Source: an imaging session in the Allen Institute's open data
# Inputs that trade places: one visual cortex neuron and 131 of its synapses

For 28 minutes a mouse watched one sequence of moving patterns over and over, and the average glutamate signal at 131 synapses of one cortical neuron changed little. Underneath that average, about a third of them were trading places. One group grew strong while another grew weak, and a few minutes later they swapped back. The neuron tended to respond more when the first group was strong. The cause is unknown, and tissue movement may have contributed.

This session recorded both sides of one cell: glutamate arriving on the dendrites, and calcium rising in the cell body. It also exposes a scattered set of inputs that tracks the neuron's output, and distant synapses that appear to belong to one axon. The inputs gave little sign of the thing the experiment was designed to find, a signal for surprise.

## The neuron and the experiment

A cortical neuron receives thousands of excitatory synapses. Each releases glutamate, unreliably, when the cell that owns it fires. A glutamate sensor on the receiving dendrite therefore reports on many other neurons at once, before their messages are combined. The sensor used here, iGluSnFR4f, belongs to a family that can detect single vesicles in the living brain (Nature Methods, 2025).

The neuron lay in primary visual cortex of a male wild-type mouse aged 20 weeks, and was being imaged for the third day. It was probably pyramidal; its layer was not documented. Fifteen stretches of dendrite, in two planes 46 µm apart, held 131 release sites, each probably one synapse or a few. Those in the plane of the cell body lay about 20 to 120 µm from it. A red calcium sensor reported the cell's output. An "output event" below is a large calcium rise, probably a burst of spikes. Response sizes are percentages of resting fluorescence.

The mouse had no task and walked on a wheel 89% of the time. It first saw drifting stripes, or gratings, in 14 directions. Then came 1,248 repeats of a sequence: gratings at 90°, 45°, 0° and 45°, followed by grey, each lasting 267 ms. In 11% of repeats the third grating was replaced. Afterwards the direction test was repeated, and gratings were shown in random order and at irregular intervals. About 56 minutes were usable. All measurements come from this one cell; other work and guesses are marked as such.

## The inputs take turns, and the neuron answers mainly one

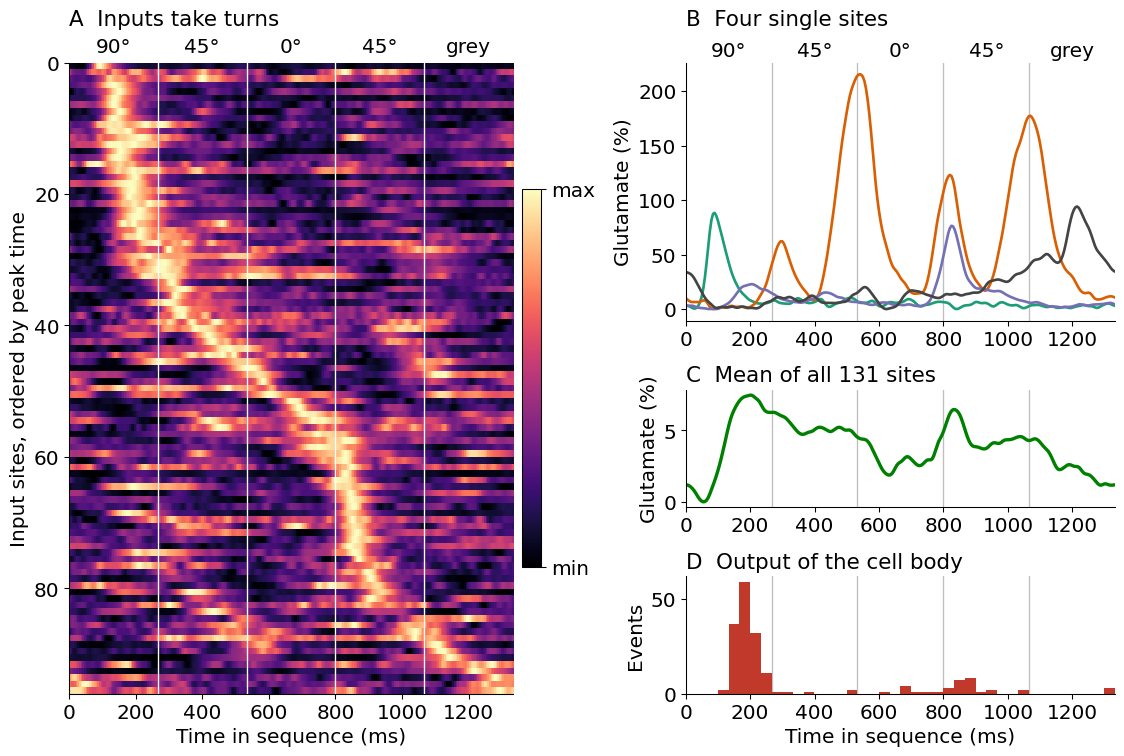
Nearly every site, 130 of 131, followed the sequence, and 96 did so with a highly repeatable time course. Most were active only briefly. The typical peak lasted about 110 ms, less than half a grating, and a particularly sharp one lasted 60 ms. Peak times agreed to a median of 15 ms between separate halves of the repeats. Together they covered the whole cycle: allowing for the delay from eye to cortex, 39 sites peaked for the opening grating, 14, 25 and 12 for the next three, and six for the grey.

Because the inputs took turns, their sum was much flatter than its parts. A typical reliable site swung by 29% over the cycle, while the average of all sites swung by about 7%.

The pattern resembles a clock, but the picture on the screen explains much of it. Sites repeated their time course when the 45° grating came round a second time (median correlation 0.68, against −0.05 for two different gratings). They also largely kept their timing when the 0° grating appeared alone, outside any sequence (0.53). The likely cause is that many sending cells fire as a stripe crosses a particular spot, as the classical simple cells of visual cortex do. Every grating started from the same position, so that crossing always came at the same moment.

The cell body was far more selective. Of 180 output events during unaltered sequences, 79% followed the opening grating, typically at 180 ms. A second crest of input, almost as high but briefer, came at the end of the 0° grating and drew only 13%. A spike threshold, perhaps helped by inhibition that builds during the sequence, could turn that small difference in input into a large difference in output.

## Two groups of inputs swap strength over minutes

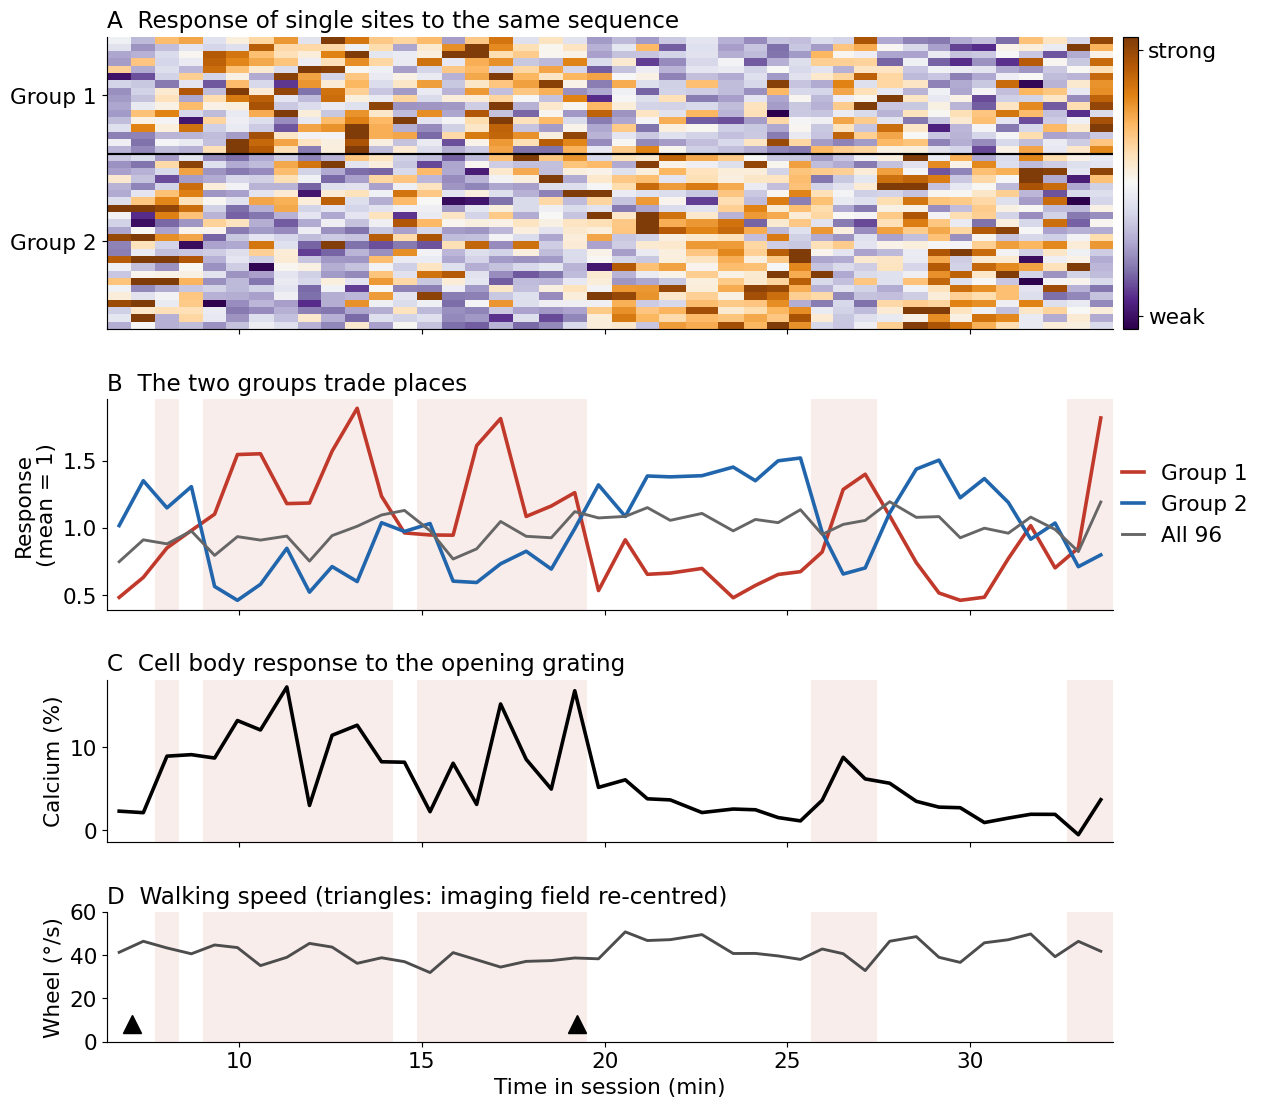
The inputs kept their timing better than their strength, meaning the glutamate they delivered. Of the 96 reliable sites, 81 waxed and waned across the block by more than trial-to-trial noise, with a typical standard deviation of 43% of their mean response.

Part of this change was coordinated. One shared pattern accounted for 17% of the slow variation, against 9% expected from independent drift. It set 16 sites against 24 others. During the periods shaded in the figure, the first group responded 1.8 times as strongly as at other times, and the second fell to 0.59 of its strength. These sizes come from repeats that played no part in choosing the groups. Each state lasted from under a minute to about six minutes. The average across all 96 sites differed by only 9% between states.

The neuron sided with the first group. Its response to the opening grating was 8.4% when that group was strong and 3.4% otherwise. The average glutamate response to the same grating was, if anything, smaller: 3.7% against 4.6%. Which synapses were active may matter more than their total, or unseen inhibition may have changed with them. The first group dominated early, before the output faded, but the link survived allowance for a steady decline (correlation 0.49, p < 0.01). It became uncertain once walking and image position were also allowed for (0.32, p = 0.08).

Tissue movement is the serious rival. Both planes showed the same alternation (0.72), but they also move together. The balance between groups correlated with image position (0.66). The largest swap, near minute 19, came as the field was apparently re-centred, and the first followed a similar adjustment. However, three later swaps had no such trigger. The groups' resting brightness differed by 3% or less between states, and opposing sites lay as little as 1 to 3 µm apart. At one site the response to 90° halved while the response to 0° grew by half, which a loss of focus could not do to a single synapse.

Walking speed was similar in the two states, 40 and 43 degrees of wheel rotation per second. From moment to moment it explained under 1% of a typical site's variance.

My guess is a slow change in arousal that favours different sending cells in turn. Arousal is known to shift the membrane potential of visual thalamic neurons (Molnár and colleagues, 2021). No pupil or gaze measurements were available to test this. A large shift of gaze seems less likely, because about nine in ten reliable inputs moved their timing by 25 ms or less, the time the stripes took to travel about one degree.

Such swings could be mistaken for learning, or could hide it. Before the sequence block, the 90° grating evoked an output event on one of 31 trials. From the second to the thirteenth minute of the block, it did so on 25% of repeats. That rise came roughly as the first group took over, and the rate later fell to 6% as all output faded.

## A scattered minority tracks the neuron's output

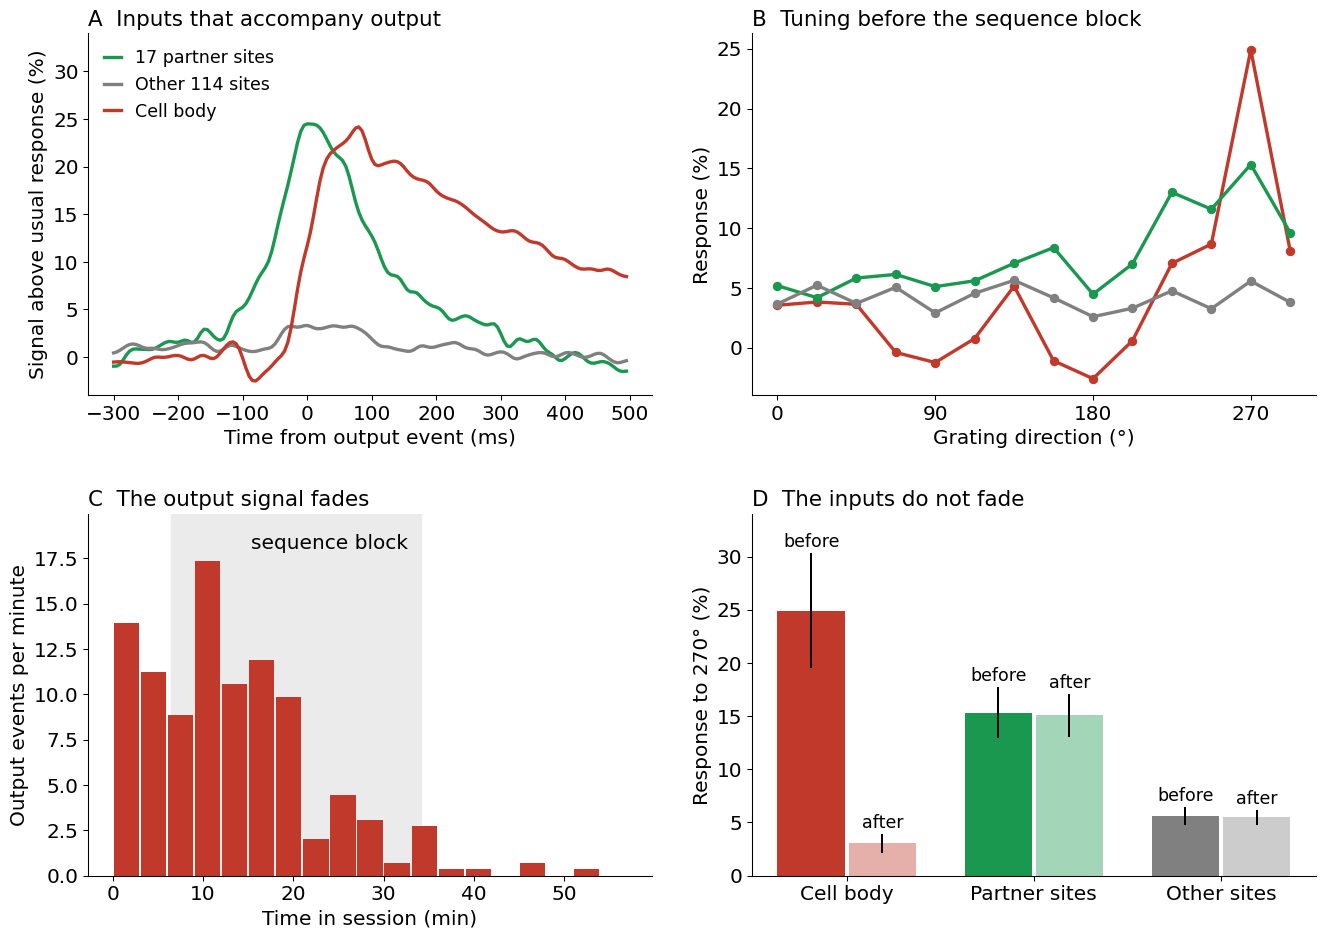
In the first direction test the neuron strongly preferred 270°, producing an event on 15 of 27 trials. Its inputs showed no such agreement. Over both tests 97 sites distinguished directions, but only 12 of them preferred 270°, and every tested direction was the favourite of at least four.

The moments of output revealed an order within this variety. Just before an output event in the sequence, 17 "partner" sites received reliably more glutamate than at the same point in neighbouring repeats. Their excess averaged 15%, against 2% at the other 114 sites, and made up about half of the total. They stood out mainly for the opening grating, and barely before the few events elsewhere in the sequence. Their glutamate rose about 50 ms before the calcium and fell while calcium was still high, so it was not red light leaking into the green signal. Some of that lead reflects the slower calcium sensor. The partners lay on seven of the 15 dendritic stretches, in both planes.

The sequence never contained 270°, only the same stripes moving the opposite way, at 90°. Yet in the earlier direction test the partners' combined response peaked at 270°, at three times its size for 90°. Their tuning matched the cell body's with a correlation of 0.81, which only 1% of random sets of 17 sites reached. The remaining sites had a nearly flat combined tuning and a match of 0.47. This likeness did not fully last. By the second test the partners' response to 90° had doubled, their peak had moved to 292.5°, and their match was no longer clearly above chance (0.62, p = 0.08).

The partners also followed the output over minutes. With the steady decline allowed for, their response to the opening grating tracked the cell body's (0.73, or about 0.45 when the two were measured on separate repeats). The other sites' response did not (0.05). Only five partners belonged to the first swapping group, but together the partners responded more when it was strong, 19% against 16%. Still, on held-out repeats a weighted combination of inputs distinguished sequences with and without output 78% of the time, only modestly better than the plain average at 71%.

Reconstructions of mouse visual cortex show that neurons with similar responses connect preferentially (Ding and colleagues, 2025). The partners may be the terminals of such an ensemble, to which this neuron belongs. They may drive it, or simply share its drive.

## The output faded while the inputs held

The lower panels of the same figure show a second surprise. Output events came about 12 times a minute during the first quarter of an hour. In the last 23 minutes there were six in all. Between the two direction tests, the cell body's response to 270° fell from 25% to 3%. Calcium in the other plane's dendrites faded too, so the cell body had not simply slipped out of focus. The partners' glutamate response was 15% both times, and the other sites held at about 5.5%.

The sampled excitation therefore did not wear out. Inhibition may have grown, or the neuron may have become less excitable. It may also have adapted to the opening grating, whose stripes had the same orientation as 270°.

A failing calcium measurement is at least as plausible. The largest events shrank progressively, as they would if the sensor were losing its range or prolonged illumination were affecting the cell. Resting red brightness had fallen only 8% by the second test, though 24% by the end. That argues against simple bleaching but does not clear the sensor. The fading should not be taken as evidence of plasticity.

## Neighbours share little, but a few distant sites release together

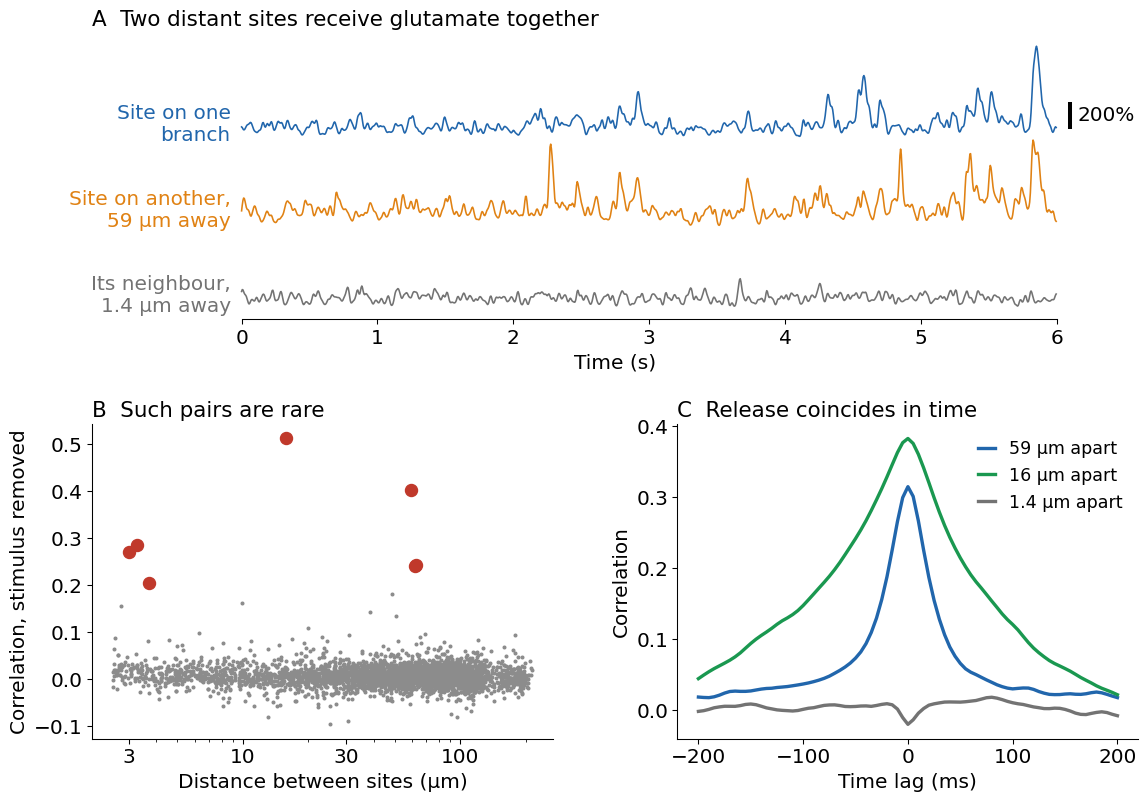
Position on the dendrite said almost nothing about what a synapse carried. Sites 2.5 to 10 µm apart on one branch had sequence responses no more alike than other pairs (correlation 0.08 against 0.07). The same held for direction tuning (0.06 against 0.04). With the average stimulus response removed, the median correlation among 8,451 pairs was 0.005, and it reached only 0.012 for sites 2.5 to 5 µm apart. Closer sites shared more, but their light may mix.

Seven pairs stood out with correlations above 0.2. They formed three small families, eight sites in all. The most striking linked sites on separate stretches of dendrite 59 µm apart. When one had a large glutamate event, the other had an event within 10 ms on 62 to 68% of occasions. Stimulus timing alone predicted 8 to 10%. Their coincidence peaked at zero lag and was 45 ms wide. A site only 1.4 µm from one of them shared none of it, which argues against tissue movement. Two sites 3 µm from the other shared it weakly, perhaps through spillover.

A second pair, 16 µm apart on one branch, correlated at 0.51 and had nearly the same direction tuning (0.87). The eight sites between them were unrelated to the stronger of the two. Both pairs stayed coupled before, during and after the sequence block. The third family spanned only 3.7 µm and is harder to separate from local spillover.

The simplest explanation is one axon contacting the neuron more than once. Such multiple contacts are known anatomically, and are more common between similarly responding cells (Ding and colleagues). If so, the 59 µm pair shows two terminals handling the same spikes differently. About one large event in six had no detectable counterpart, and event sizes at the two sites were only weakly related (correlation below 0.2). That is expected if each terminal releases by chance, though measurement noise contributes. Two tightly synchronised sending cells remain possible. This pair's direction tuning also matched poorly (0.16), although one member had no reliable tuning to compare.

## Broken sequences mostly revealed ordinary tuning

Theories of predictive coding propose that cortex signals departures from what it expects. At first sight these inputs did. Replacing the third grating with 90° raised glutamate at about 30 sites and lowered it at nine. The average rose by 4.3 ± 0.8 percentage points (mean and standard error).

But the same grating did about as much in a random stream, where it broke no rule. The surprising version was only 0.7 ± 1.0 points larger. At most three sites responded more to it, and about five responded less. One site looked like an ideal error detector, responding about three times as strongly to the misplaced 90° grating as to the expected one that opened the sequence. It responded just as strongly in the random stream.

One result leans the other way. Across all sites, the misplaced grating exceeded the opening one by 2.3 ± 0.8 points. However, the opening grating followed grey, and gratings after grey were also about 1.3 points weaker in the random stream.

Omitting the third grating lowered ten sites and raised one. No site responded more to this unexpected grey than to the expected grey that ended each sequence. Showing 45° again in place of the third grating raised seven sites and lowered three, with an average change of only 1.0 ± 0.5 points. The cell body produced events on three of 34 substitutions with 90°, and on none of the 98 other violations.

These inputs seem mainly to report what is on the screen. Feature preferences may also explain other mismatch signals in mouse visual cortex (Muzzu and Saleem, 2021), though that is disputed. After four days of sequence training, Knudstrup and colleagues (2024 preprint) found no significant error response to substitutions, but did find one when a grating was held in place of its successor. Half an hour may be too short for that to develop; what this mouse saw on earlier days is unknown. With about 33 trials per violation, and a control recorded later in a changeable cell, small error signals could have been missed.

## A few inputs signal that the stripes have gone

Averaged over directions, isolated gratings excited 65 sites and suppressed eight. Five sites were more active after a grating ended than during it, peaking 80 to 250 ms after its end. The most unusual fell about 25% below its grey-screen level during gratings, then rebounded to about 40% above it.

One of the sequence violations was a stripeless screen changing in brightness. Its light evidently leaked into the microscope, because both red and green signals rose with no visual delay. With that light allowed for, six sites still responded, four of them among those that gratings suppressed. The neuron may thus receive a small stream from cells that favour uniform fields, or that rebound when released from inhibition. Without a matched control, these responses cannot be credited to surprise.

The inputs as a whole showed little short-term fatigue. A repeated grating evoked 4.8% after a 0.13-second pause and 4.7% after a 1.5-second pause. The grating after an omission was actually 2.2 ± 0.7 points weaker than usual, as though continuing stimulation helped keep the sending cells active.

For this neuron, then, the response to a repeated scene rose and fell over minutes, and a scattered handful of inputs tracked it better than their average did. Whether other neurons share the same alternating groups, and whether the pupil tracks them, are the natural next questions.

